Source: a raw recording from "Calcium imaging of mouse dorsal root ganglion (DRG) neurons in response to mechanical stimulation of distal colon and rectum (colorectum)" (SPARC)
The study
The authors image dorsal root ganglia (T12 to S1) still connected to the mouse colorectum ex vivo, to characterize how colorectal sensory neurons respond to mechanical and chemical stimuli and where they lie.

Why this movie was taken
It is one of many recordings made to test ganglion neurons with mechanical stimuli. It shows the S1 ganglion of mouse 20200924 (saline group); the file name indicates graded colorectal distension (15 to 60 mmHg). "Lyr2" probably means a second focal layer. VGLUT2 sensory neurons express GCaMP6f, brighter when calcium rises; only a small share of a ganglion's neurons serve the colon. Left: widefield fluorescence, reduced in size. Right: the same field aligned, showing local rise over baseline relative to surroundings (black none, white 7%), lightly smoothed in space and time. It hides field-wide changes; focus shifts, movement or debris can light it up, and rings or crescents during shifts are probably dust. The 175 frames are one in 7 of 1225, so brief events can be missed. No time stamps, stimulus onsets or reliable scale are recorded; complete recordings of this series last about 30 to 35 s.

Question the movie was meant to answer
Do any neurons in this ganglion change their calcium signal during colorectal distension, and if so which, when and for how long? It may be uneventful.

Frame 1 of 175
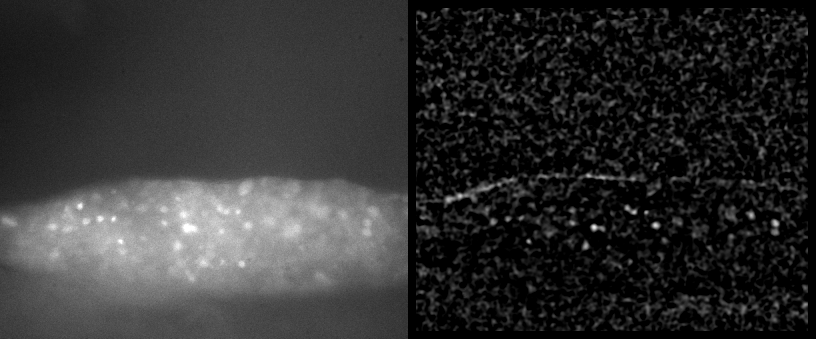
The S1 dorsal root ganglion holds the cell bodies of sensory neurons whose peripheral axons, some of them still attached to the colorectum, end in the gut wall. Stretching the wall should open mechanically gated channels in those endings. If the depolarization triggers spikes, they travel up the axon and can invade the soma, where voltage-gated calcium channels open and GCaMP6f brightens. Calcium then falls over roughly a second as pumps clear it and the sensor releases it. Graded distension therefore asks which somata are driven by colonic stretch, at what threshold, and whether they adapt. Only a few should respond, because most S1 neurons serve other targets.

At this moment the ganglion shows a resting mosaic: many dim or blurred somata, some below the focal plane, and a scattering of small bright ones. That brightness may reflect high resting calcium, strong GCaMP expression or sharper focus, and does not by itself mean firing. Several of the bright somata, including a close pair near one end of the ganglion, already read slightly above baseline. The ganglion's edge, which has no somata of its own to fire, lights up too, so a small shift in position or focus, or early bleaching, probably explains much of this. No distension response can be claimed yet.

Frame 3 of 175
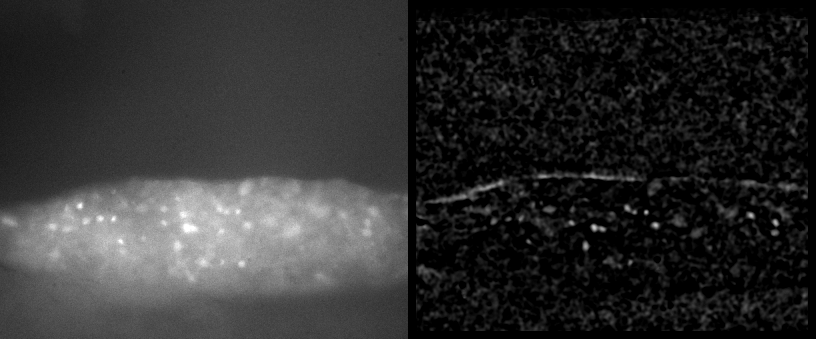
The ganglion's neurons stay at rest over these few tenths of a second, with no soma showing the fresh calcium rise that a spike burst arriving from the colon should produce. The same small bright cells, including the close pair near one end, still read slightly above baseline. None clearly climbs, and one or two look a little weaker, though by no more than the flicker between frames.

The ganglion's margin has meanwhile become a more continuous bright line along most of its length. Because an outline cannot fire, this strengthens the earlier reading that the tissue sits slightly displaced or differently focused relative to its baseline position. The cells' shared, steady excess probably has the same origin, perhaps with some bleaching, although tonic activity in a few of them cannot be excluded. Colonic stretch could tug the ganglion through its nerve, but nothing here ties the shift to distension.

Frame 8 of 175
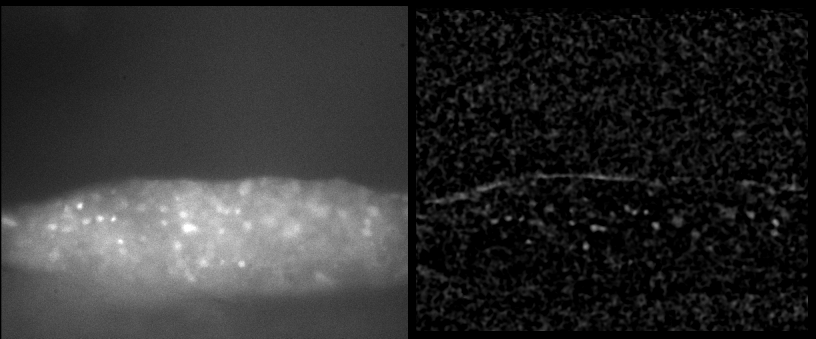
The ganglion's neurons remain at rest over about a second, and none shows a calcium rise suggesting afferent spikes. Instead, the small bright somata lose some of their slight excess over baseline, most clearly by the latest frame, while the ganglion's margin dims with them. Calcium could clear from a firing soma in this time, but clearance cannot dim an outline. The shared decline therefore favours a change in position or focus, perhaps with bleaching, over neurons that were active and are now recovering. It weakens the case for tonic firing without excluding it in a single cell.

The ganglion itself has just begun to move as a whole: it stays put until the last two frames, when realignment leaves an empty strip along the field's edge. An abrupt start like this suits a filling colon pulling on the ganglion through the attached nerve, so this may be the first pressure step arriving. Stage or bath movement would look the same for now; whether the ganglion holds the new position and then returns should tell.

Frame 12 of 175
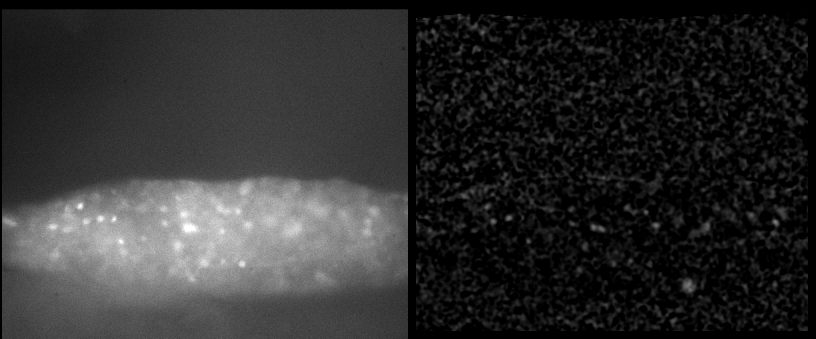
One neuron now appears to be raising its calcium, the first candidate response in this ganglion. A round, soma-sized patch near the margin opposite the previously bright outline emerges faintly, then strengthens over about half a second. Its fixed place and steady climb, to about 4% above its resting fluorescence, fit spikes invading a soma and opening calcium channels faster than pumps can clear the load. The patch is diffuse and no distinct bright cell lies there, so this is probably a dim or deeper neuron outside the sharpest focus.

The rise comes just as the ganglion finishes its first displacement and stops in the new position. The bright outline and small bright somata fade because the tissue has left its starting place and sharpest focus, so a general shift would dim this cell rather than single it out. If the filling colon is what pulled the ganglion, this is what a sensitive stretch afferent should do, firing within about a second of the wall being loaded. A spontaneously active neuron could coincide; its duration and any repeat with a later displacement must help decide.

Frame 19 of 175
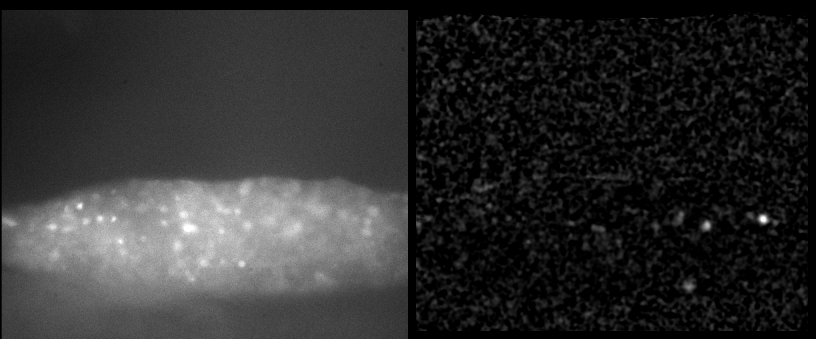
Two neurons toward one end of the ganglion now raise their calcium, and they are stronger candidates than the diffuse patch near the margin. One compact soma goes from barely above background to the strongest signal in the field, gaining about 9% within roughly a second and still climbing. A second, nearer the middle, climbs more gradually from a faint earlier excess to about 6% and overlies a blurred bright cell. A continuing climb fits repeated spikes invading the soma, with calcium entry outpacing clearance. A weaker patch beside the second cell is ambiguous.

The ganglion has held its new position throughout, the other small bright somata stay flat or dim, and the margin stays faint, so movement explains these isolated gains poorly. A few cells recruited one to two seconds after an abrupt, sustained displacement is what a first distension step might produce, with the slower climb perhaps reflecting weaker drive. Spontaneous firing remains possible. The diffuse patch persists at about its earlier strength, which fits continued firing in a deep cell while the stretch lasts.

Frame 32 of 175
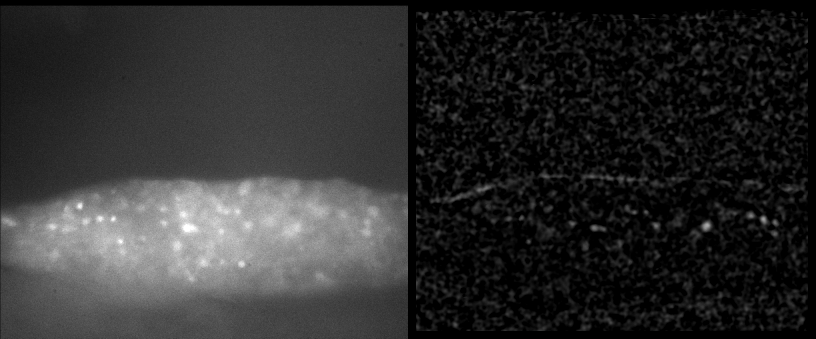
The compact soma near one end of the ganglion fires in at least two bouts while the ganglion is held displaced, then loses most of its calcium. It peaks at about 13%, falls to about 2% within a second, rebounds to about 8% and is weak again by the latest frame. Spike trains that slacken and resume would do this, as in an adapting afferent. The neuron nearer the middle also dips briefly and recovers, staying moderately elevated. The diffuse patch near the margin fades, returns and fades again on a similar timescale. The ganglion's position and the other bright somata stay steady through these swings, so bursts of spikes explain them better than movement.

In the latest frame the ganglion moves about halfway back toward its starting position, and the margin and several small somata brighten because focus recovers. It had been held displaced for 24 frames, about five seconds. Distension in this preparation is given as 5-s steps of 15, 30, 45 and 60 mmHg (PMC6513768), so this was probably the 15 mmHg step and its release. Three somata, all active only after it began, are therefore probable low-threshold colonic afferents, although the link rests on timing alone.

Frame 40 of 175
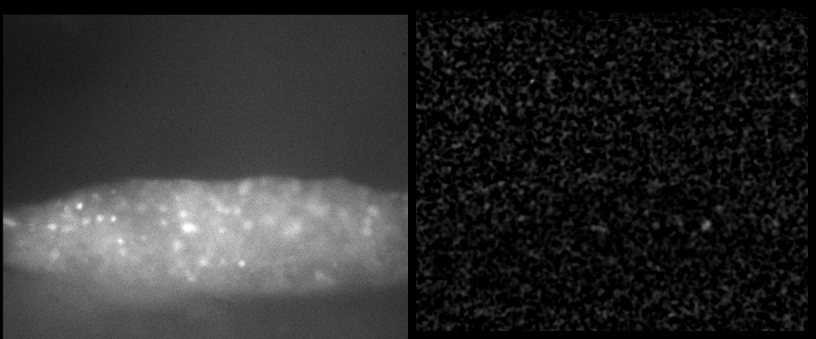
The compact soma near the end clears its calcium to baseline within about half a second while the ganglion rests between displacements, as expected of a stretch afferent unloaded by deflation. The neuron nearer the middle does not follow: it strengthens to about 8% over the first second, then falls by roughly half just before and during the next displacement, keeping a faint excess. Its firing therefore outlasts the stimulus, so it is either an afferent with a prolonged after-discharge, perhaps held by residual distension, or a spontaneously active cell.

The small somata and the margin stay bright together while the ganglion is nearer its starting position and sharper focus, and fade together when it jumps. Neurons firing independently would be unlikely to follow an outline that has no calcium signal, so these are focus changes rather than recruited afferents.

The jump in the latest frame carries the ganglion about half as far again as the first one, after a rest of eight frames, just under two seconds. A larger pull at the next pressure step would do this, so this is probably the onset of the 30 mmHg distension.

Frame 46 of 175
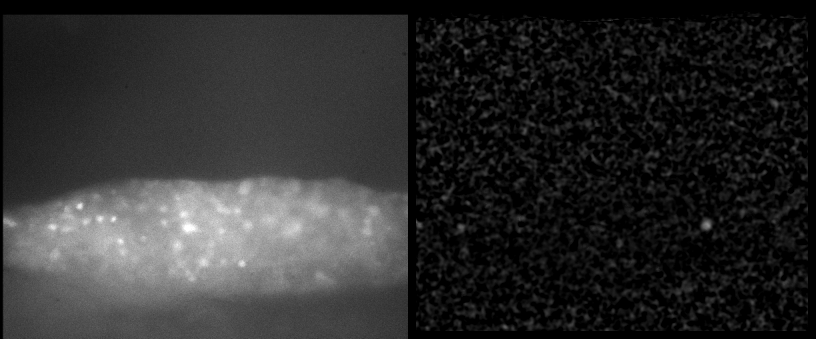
One neuron now raises its calcium alone while the ganglion is held in its second, larger displacement. It is the same cell nearer the middle that kept a faint excess after the jump, and it climbs over about half a second into a round, soma-sized signal, then roughly holds. Repeated spikes invading the soma would do this, with calcium entry outpacing clearance and then balancing it.

This rise comes while the margin stays dark, the ganglion keeps still and nearly all neighbouring somata stay flat, so displacement explains it poorly. The gain is modest, a few per cent over a blurred bright cell, which is why it hardly shows without comparison to baseline. A small soma toward the opposite end shows a faint excess only in the latest frame, too weak to call recruitment.

The dip and climb follow the probable 30 mmHg step, so stretch may be driving the cell again. However, it also stayed active between the two steps, so a spontaneously active neuron whose bursts happen to fall here remains possible. The compact low-threshold candidate near the end has not yet responded to this step.

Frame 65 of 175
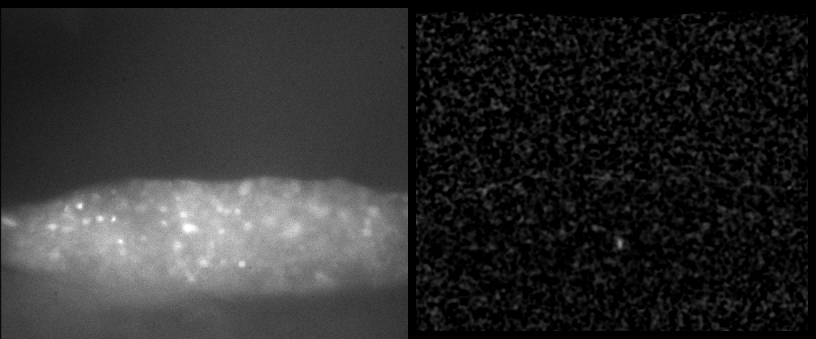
The neuron nearer the middle completes a burst of activity while the ganglion is held displaced, strengthening the case that it really fires. It climbs for about another second to about 8%, holds briefly, then loses most of its signal over about a second, leaving a faint remainder. This fits a spike train that stops, after which pumps clear calcium and GCaMP6f releases it. The fall comes about a second before the ganglion moves, so the neuron stops while the colon is probably still stretched, as an adapting afferent or an independent burst would.

The compact soma near the end is recruited again. It is the same cell that fired during the first displacement, now reaching only about 4% and fading within about a second. A second response in one soma makes stretch drive more credible, and its smaller size suggests the ending or the spike generator has not recovered from the first step.

A small central patch strengthens as the main neuron falls and then persists. It ramps slowly and has an elongated shape, so local focus change is likelier. In the latest frame the ganglion moves back after about five seconds, as at the release of the first step.

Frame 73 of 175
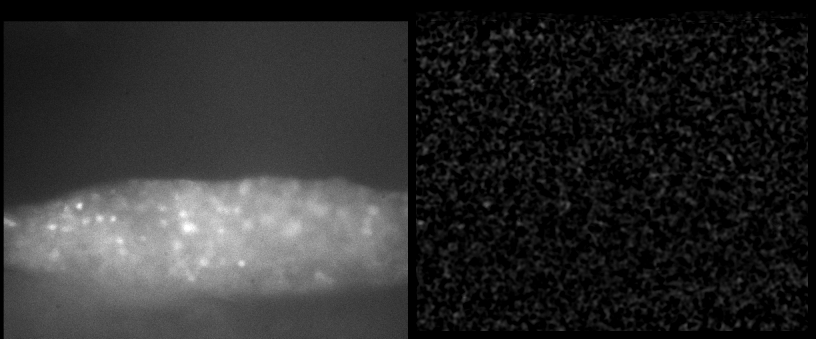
The ganglion's neurons show no convincing new calcium response while the tissue rests between displacements. For eight frames, just under two seconds, the ganglion stays back near its starting position, and the margin and many scattered small somata, including the brightest central ones, gain a slight excess as focus recovers. Neurons with different targets and thresholds would be unlikely to rise and recover in step with an outline that cannot fire, so focus explains this better than recruitment.

The neuron nearer the middle keeps only a small excess and loses it by the end, so it is quietest when the colon is probably deflated. The small central patch fades over about half a second to a second as the other structures sharpen, which suits an out-of-focus structure better than a firing cell.

In the latest frame the ganglion jumps again, farther than at either earlier step. Three jumps of increasing size, each held about five seconds with a short return between, match graded distension better than bath flow or stage drift. This is therefore probably the onset of the 45 mmHg step.

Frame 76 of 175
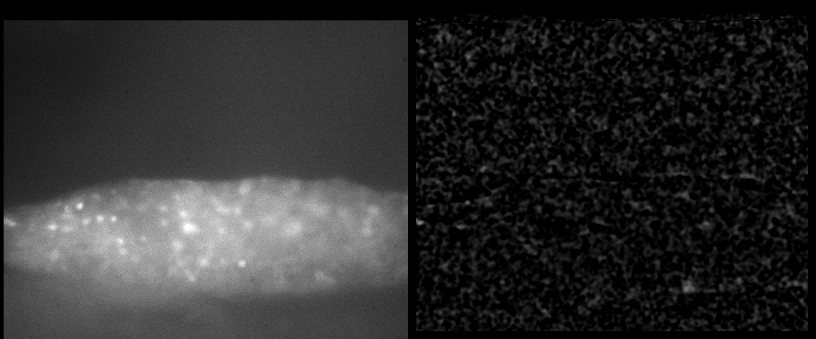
As the ganglion settles into its third and largest displacement so far, one neuron at its edge begins to fire. A compact, roughly soma-sized patch on the margin opposite the usual bright outline emerges about half a second after the jump and becomes distinctly stronger in the latest frame, about 3% above rest. It lies exactly where the earlier diffuse patch appeared just after the first displacement. The same place lighting up twice, each time soon after a step, fits a deep or dim afferent excited by the onset of stretch.

The patch does lie on a moving edge, where both long margins return as broken bright streaks. However, neighbouring stretches of that edge gain far less, so displacement alone is unlikely to account for it. Several bright somata gain a thin bright rim around a darker centre. Calcium entry should brighten a cell body broadly, so these rims fit blurring as the pulled ganglion leaves focus.

The neuron nearer the middle begins to recover a small excess, too little yet to call a response.

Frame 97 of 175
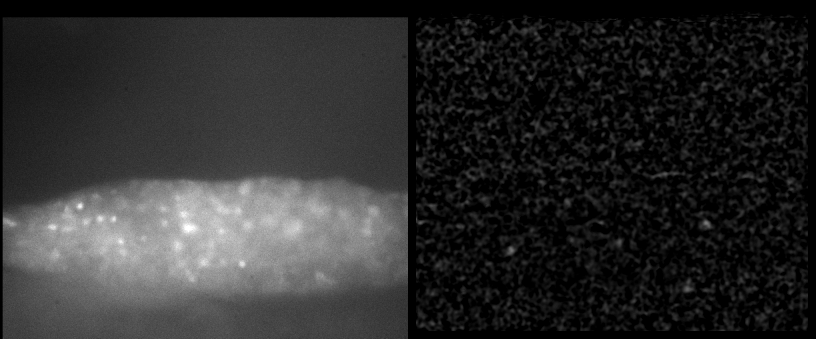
One neuron raises its calcium in pulses while the ganglion is held in its third displacement. The cell nearer the middle climbs to about 5%, nearly falls to rest, returns as the strongest signal in the ganglion at about 8%, weakens, and partly recovers by the latest frame, all within roughly four seconds. Position and focus stay steady through these swings and neighbouring somata do not swing with them, so separate spike bursts, with pumps clearing calcium between them, explain the pulses better than movement. The rings around other somata reflect the ganglion's continuing defocus.

The edge patch brightens for about a second and a half after the step, to about 4%, then fades although the displacement persists. A displacement artefact should last as long as the displacement, so this favours a rapidly adapting response to stretch onset; later flickers there are weak.

A compact spot toward the opposite end emerges in the latest frames as the ganglion starts to return, too late to call recruitment. The middle neuron's bursts have no fixed timing to the step, so distension may support its firing without setting each burst.

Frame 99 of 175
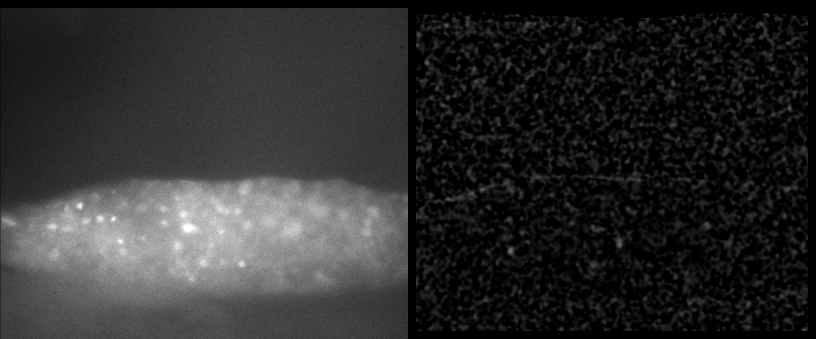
Calcium signals in the candidate neurons diverge as the ganglion returns toward its starting position, probably as the third distension is released. The neuron nearer the middle dims, then nearly disappears, all within about four-tenths of a second. Its calcium is small, so pumps could clear it if spiking stops when the colon is unloaded. The loss coincides with movement of the whole tissue, so part of it may be focus, but the return improves focus and should not by itself hide the cell.

The compact spot toward the opposite end persists through the return, so it is more than single-frame flicker, but it does not grow. It cannot be a simple follower of stretch if it continues as the load comes off. A small, elongated central patch strengthens slightly, in the same place as the one seen earlier, and again appears unrelated to any jump in calcium. The margin's thin streak returns because the outline is coming back into its sharper position. Whether the spot outlasts the release should help decide whether it is an after-discharge, a spontaneous burst or an artefact.

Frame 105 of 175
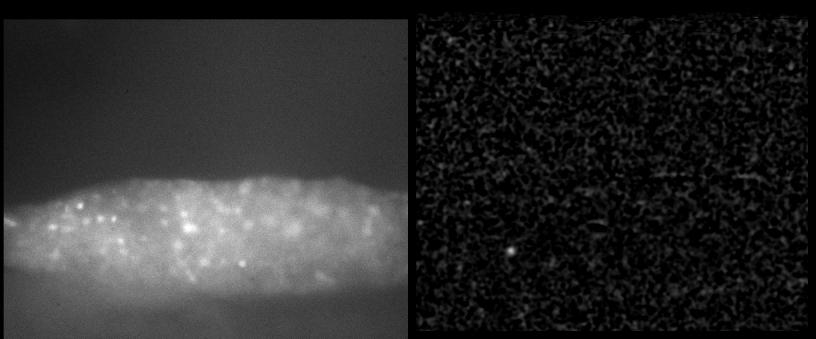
One neuron toward the end opposite the earlier candidates raises its calcium while its neighbours stay flat, most clearly after the third distension has probably been released. Its compact signal stays at about 2 to 3%, then climbs over about half a second to about 5% as a round, soma-sized spot, the strongest in the ganglion. Renewed or faster spiking would do this, with calcium entering the soma faster than pumps clear it.

The ganglion stays still near its starting position for most of the climb and jumps only in the latest frame, while the margin streak fades and the elongated central patch is lost. Movement therefore explains this cell poorly, though it is dim and blurred. The timing argues against simple stretch drive: the neuron was just appearing as the previous step ended and fires most strongly between steps. A late discharge after strong distension or a spontaneous burst fits better.

The jump in the latest frame comes after the same brief rest as before and is probably the start of the next pressure step.

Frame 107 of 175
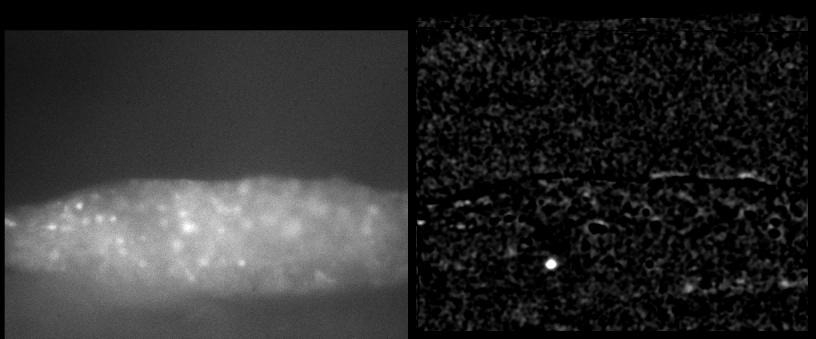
A second neuron raises its calcium sharply as the ganglion is pulled to its farthest position yet, just as the previous candidate weakens. Several soma widths nearer the middle, a round, soma-sized signal appears from background and reaches about 16% above rest within about four-tenths of a second, the strongest in the movie so far. A high-rate spike burst invading the soma could do this, opening enough calcium channels to outpace the pumps.

The displacement is the fourth and largest, so this is probably the onset of the 60 mmHg step. The soma showed no rise during the three smaller displacements, which is what a high-threshold afferent should do. High-threshold muscular afferents made up 45.5% of S1 colorectal afferents in an earlier study (PMC6513768). Many other somata show dark centres with thin bright rims as they blur, and the margin returns as a streak, but the new signal fills its whole area and the cell brightens in the fluorescence itself, so blurring explains it poorly. A drifting particle is not excluded until the signal's course is seen.

The previous candidate drops to about 2%, which suits a burst that was already ending.

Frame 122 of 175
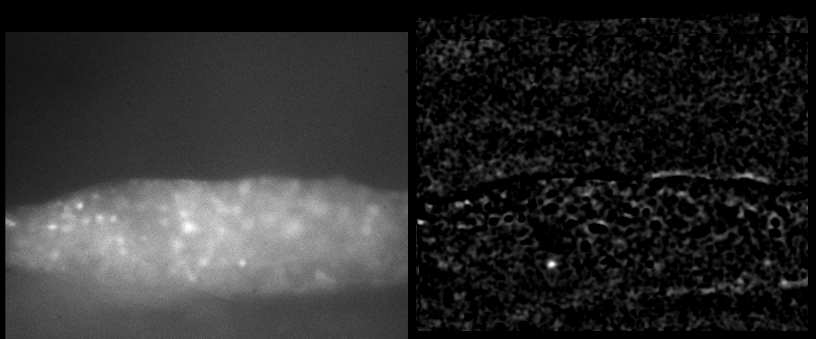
The neuron recruited at the largest displacement peaks early and then adapts while the ganglion is still held there, the best evidence of a stretch response in this movie. Its calcium reaches about 24% above rest within a second of the jump, sags to 16 to 20% for a further second and a half, then falls by more than half within about a second. A high-rate spike burst that slows and then largely stops, with pumps overtaking calcium entry, would produce this course. The signal stays fixed, fills the soma and is visible as a bright cell in the fluorescence itself. It declines while position, margin streak and blur hold constant, so a jolt into focus or a drifting particle fits poorly.

A smaller spot near the opposite end emerges during this response, strengthens over about a second to about 6% as the main cell falls, then nearly disappears. It too starts and ends within the same hold, so it may be a second, weaker afferent recruited late by the probable 60 mmHg step, though no distinct soma is visible there. Its delay of about a second and a half could reflect a slowly yielding wall or an independent spontaneous burst.

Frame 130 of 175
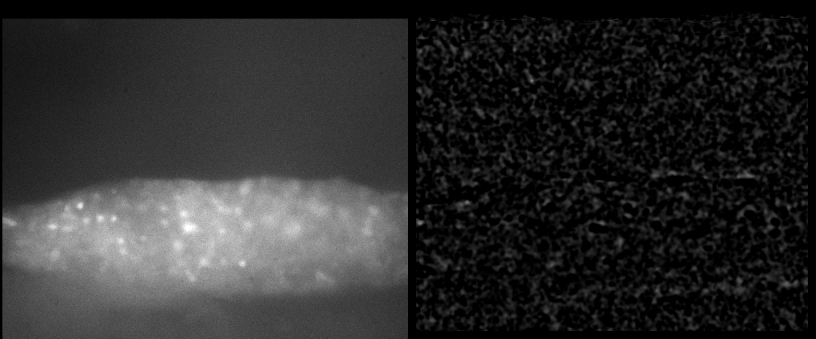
The neuron recruited at the largest displacement now finishes its transient, which makes it the best-supported responding cell. Its signal roughly halves within about half a second, then fades more slowly to about 2%. A fast drop with a slowing tail fits a spike train that has stopped, leaving pumps to clear calcium and GCaMP6f to release it.

Most of this fall occurs while the ganglion is still held displaced and the margin streak and rims around dark-centred somata persist. These fade only in the latest frame, as the ganglion jumps most of the way back and its small somata sharpen. A cell merely held in focus by the displacement should have stayed bright until that return, so focus change explains the decline poorly.

The hold again lasts 24 frames, about five seconds, as at each earlier step, so this return is probably the release of the 60 mmHg distension. The neuron started with that step and adapted almost to silence before it ended. That favours an adapting high-threshold colonic afferent over a spontaneous burst, although one response to one step cannot exclude coincidence.

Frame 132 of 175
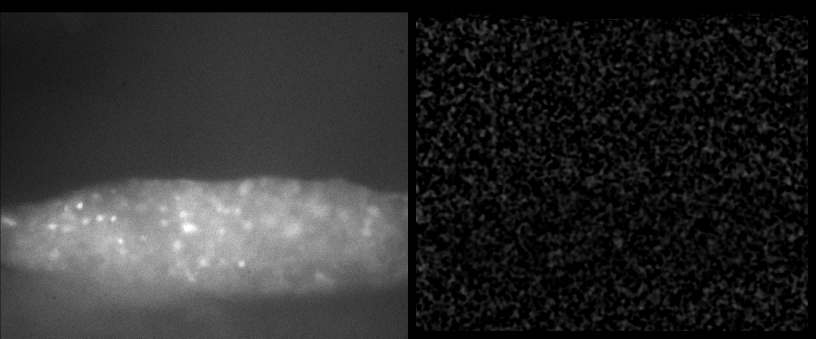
The ganglion's neurons return to a quiet state as the tissue settles. Over about four-tenths of a second, the margin streak and the rims around dark-centred somata disappear together, mostly in the first half, and no soma gains calcium. Shared loss from cells and an outline that cannot fire fits the ganglion moving back toward its starting position and focus, not many neurons clearing calcium at once.

One faint, soma-sized patch, probably the last trace of the neuron that finished its transient, outlasts most of this change and then sinks almost to background. Slow residual calcium clearance would explain that, but it is now too close to the flicker to carry weight.

The return, like those after the earlier steps, probably marks deflation of the colon, so stretch afferents have lost their drive. The quiet now is what unloading predicts. The best-supported neuron had fallen silent before this release, so its silence reflects adaptation rather than unloading.

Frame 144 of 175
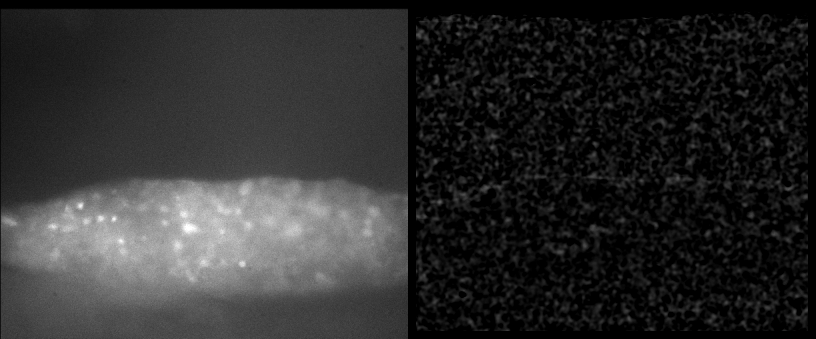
The ganglion's neurons stay quiet for about two seconds, with no soma showing a calcium rise clearly above the flicker. The faint trace left by the neuron that finished its transient is still just detectable early on, then lost. It does not rebound, so deflation triggers no renewed spiking there, or too little to register.

Late in the interval, a few faint patches appear in the central ganglion, one of them roughly over its brightest soma. The sharpest, a tiny spot, fades within about two-tenths of a second. The patch near the bright soma lingers weakly while a thin, broken line returns along the margin. Bright cells and an outline gaining signal together fit the ganglion creeping slowly back toward its starting position and sharper focus, as it did more abruptly after each earlier step, rather than spikes arriving from the gut.

The slow creep probably reflects the stretched gut and nerve relaxing after the strongest pull. With the colon probably deflated, the lull shows that none of the earlier candidates fires steadily at rest over these two seconds.

